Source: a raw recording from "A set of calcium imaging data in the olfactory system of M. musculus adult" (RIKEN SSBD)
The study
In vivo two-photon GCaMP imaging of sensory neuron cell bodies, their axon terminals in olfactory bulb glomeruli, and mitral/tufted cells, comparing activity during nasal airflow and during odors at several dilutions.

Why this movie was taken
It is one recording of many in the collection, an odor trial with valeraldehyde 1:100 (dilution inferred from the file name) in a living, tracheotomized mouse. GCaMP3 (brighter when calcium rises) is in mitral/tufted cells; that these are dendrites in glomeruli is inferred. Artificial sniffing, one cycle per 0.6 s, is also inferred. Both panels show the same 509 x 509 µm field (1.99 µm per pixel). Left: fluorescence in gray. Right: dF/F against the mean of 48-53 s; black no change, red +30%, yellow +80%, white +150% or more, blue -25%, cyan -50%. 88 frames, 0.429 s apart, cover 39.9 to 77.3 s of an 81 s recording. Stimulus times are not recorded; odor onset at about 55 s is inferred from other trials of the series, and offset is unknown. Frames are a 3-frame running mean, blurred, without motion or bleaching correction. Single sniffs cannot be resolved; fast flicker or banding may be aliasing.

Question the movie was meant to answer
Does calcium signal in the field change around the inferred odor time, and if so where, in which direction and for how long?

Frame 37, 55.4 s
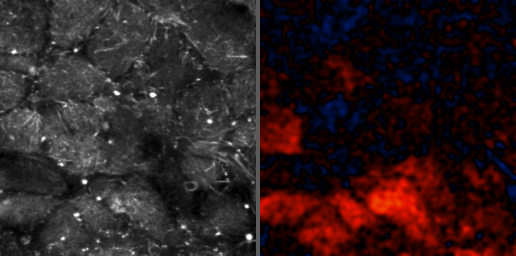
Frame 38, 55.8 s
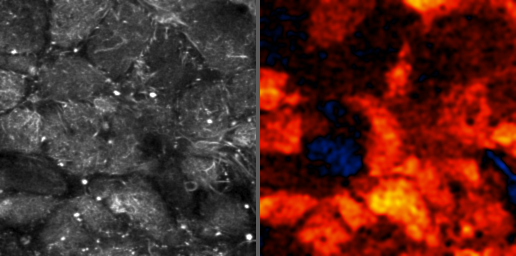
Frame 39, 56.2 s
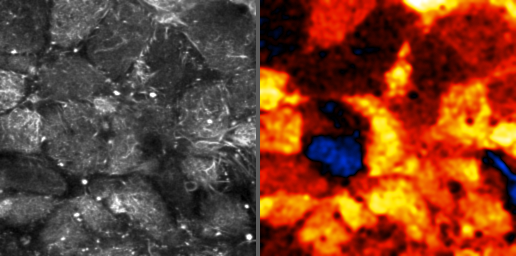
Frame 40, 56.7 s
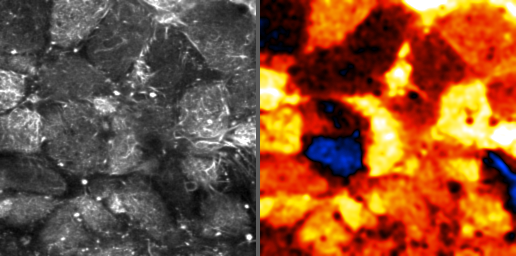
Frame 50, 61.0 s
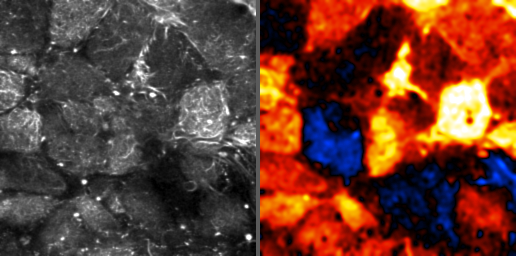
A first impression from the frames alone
One tuft is excited, then suppressed below rest during odor, then excited again after the collective fall. Seen: the tuft rises first (55.4 s), peaks near +70% at 56.2 s, is back at rest by about 59.7 s and reaches about -10% by 67.4 s. It turns at 68.3 s, when other tufts fall, and climbs to about +30% at 72.6 s. The rebound takes about 4 s, much slower than the onset. Established: sensory axons can adapt or enter depolarization block under strong drive, and GABAergic circuits can rebound. Inference: as odor thins, a high-affinity input may pass back through its firing range. A slow rebound fits falling concentration or recovery of axons better than an instant release from inhibition. Rebound time could therefore report receptor affinity.

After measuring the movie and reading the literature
Odor switches one glomerulus on, off, then on
In one imaged field of a mouse smelling valeraldehyde, a patch of output-neuron dendrites lights up for a few seconds, goes quiet and loses its sniff rhythm while the odor lasts, and comes on again with a sniff rhythm for at least nine seconds when most other patches fall; it does this in all three recordings of that field, for a reason these movies cannot show.

What decides the cause could not be tested: there is no stimulus trace, dilution series, sensory-terminal movie or drug, and all three movies show one field. The response itself is solid. The tuft below the dark seam jumps to +64% at 56.2 s, returns to rest by about 59-60 s, settles near -8%, turns upward at 67.8 s as most others fall, and holds about +28% around 70-74 s. The other two movies give +71/-7/+43% and +62/-8/+25%. On a grid, 11 of 441 blocks show on-dip-on in all three movies: 9 in this tuft and 2 in a smaller patch on the left. Outline, texture and drift tests argue against motion.

Several details fail. Onset order follows the raster, so 'rises first' is not established. The dark gap beside the tuft also drops by 4-8% and does not recover, so true suppression may be smaller. The off rise took 2.1-4.8 s. The tuft's bright corner behaves differently and had no clear dip in one trial.

A weak rhythm at the frequency where a 0.6 s sniff would alias adds a clue. In the tuft it is 0.008-0.009 before odor, 0.001-0.003 in late odor and 0.027-0.031 afterwards. The second patch loses and regains it, exceeding its pre-odor level only modestly. A plainly suppressed glomerulus keeps its rhythm during odor. Yet a strong off-phase rhythm is common: 46 of 441 blocks have it, including glomeruli that stayed active. Loss and stronger return together occur in 11 blocks, all in or at the edge of this tuft. The running mean attenuates this rhythm about fivefold and cannot create it.

My inference is that sniff-coupled drive stops under strong odor and resumes as it is withdrawn. Loss at or before the sensory terminals is slightly preferred (45%), because glutamate input adapts more and loses sniff coherence at high concentration (PMC8059884). Bulbar inhibition is nearly as likely (38%): glomeruli that decline with concentration are modelled with interglomerular inhibition (PMC11908152), and ON+OFF types were seen in output but not input (PMC8474650). Intrinsic rebound remains possible, since the rhythm alone does not exclude it. The affinity-clock idea is untested.

The nearest known result is PMC8474650, with 28 of 500 output measurements showing ON and OFF responses. What may be new is only the loss and return of sniff rhythm between them, in two patches of one field. The likely source paper could not be opened, so its figures remain unchecked.

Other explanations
1. Inhibition within or between glomeruli, released at offset, about 38%. For: glomeruli whose response falls with concentration are among the more sensitive and are modelled with interglomerular inhibition (PMC11908152); ON+OFF in output but not input. Against: release alone should restore rest, not +25-43%, unless residual odor or rebound adds to it.
2. Post-inhibitory intrinsic rebound of mitral/tufted cells, about 10%. For: the turn coincides with the fall of the others. Against: seconds-long rise and at least 9 s duration. The off-phase rhythm is only weak evidence against it.
3. Motion, focus, bleaching or vascular artefact for the whole trace, about 3%. Against: stable texture, flat baseline, outline-specific, repeats. As a contributor to the negative dip alone, about 40%: the dark gap also goes negative.
4. Two glomeruli or overlapping dendrites in one outline, about 25% as a partial contributor, not exclusive of the others. For: bright corner differs; on-off pixel correlation 0.15-0.36. Against: the corner-excluded part alone has all three phases.
5. A second odor pulse or valve change at offset, about 4%. No stimulus trace exists, but most excited glomeruli fall at that moment.

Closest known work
Nearest, opened at passages: PMC8474650, mouse mitral/tufted glomeruli, two-photon: 28/500 measurements with both an ON and an OFF response, 2/500 OFF only, 9/500 suppressed; complex types not seen in input. Same: ON+OFF output glomerulus. Left as new: a dip between the two with loss and return of the sniff rhythm, not in the passages read.
PMC8059884 (opened), glutamate input onto mitral/tufted dendrites with artificial inhalation: transient responses, 3.5% biphasic, more adaptation and less sniff coherence at higher concentration. Same: loss of sniff-locked drive under strong odor. Differs: input rather than calcium, 2-4 s odor, no off-phase return in the passages read.
PMC11908152 (opened): 39% of glomeruli increase then decrease with concentration, and these are more sensitive. Differs: across concentrations, not in time.
PMC3578271 (opened at passages): OFF responses in juxtaglomerular neurons. Differs: cell type.
PMC7198493 (opened at passages): receptor neurons silenced under cAMP overload when OMP is missing. Differs: knockout.
PMC5890244 (opened at passages): restricted to the first sniff, not informative here.
PMC4585128 and PMC5186757 (abstract only): habituation; cockroach ON and OFF receptor neurons.
PMC6666444 (Lecoq 2009, recalled as the most relevant lead) was not in the open collection.

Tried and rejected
Motion as the cause: registration and simulated shifts give about 1%. Different outline or plane: overlap and texture argue against it; small depth changes remain possible. 'First responder': confounded with scan order. An off-phase rhythm as a special signature of this tuft: rejected, 46 of 441 blocks show it. Fall time constant as a measure of cessation (0.9-1.15 s): depends on the offset and running mean, not used. Whole-tuft uniformity: rejected.

Could processing have made it? The 3-frame mean passes only 0.19 of the amplitude at 0.664 Hz, so it weakens the rhythm about fivefold rather than creating it; it applies equally to all phases and tissue. It does broaden the onset and blur timing by about one frame. The rhythm is aliased, so the true sniff rate is inferred. Windows hold 15 frames; three detrending orders and a second odor window gave the same result. dF/F without offset subtraction changes amplitudes, not order. The ROI came from the main movie's off phase, favouring its off amplitude; the grid count does not use that ROI, but its thresholds were chosen after seeing the traces.

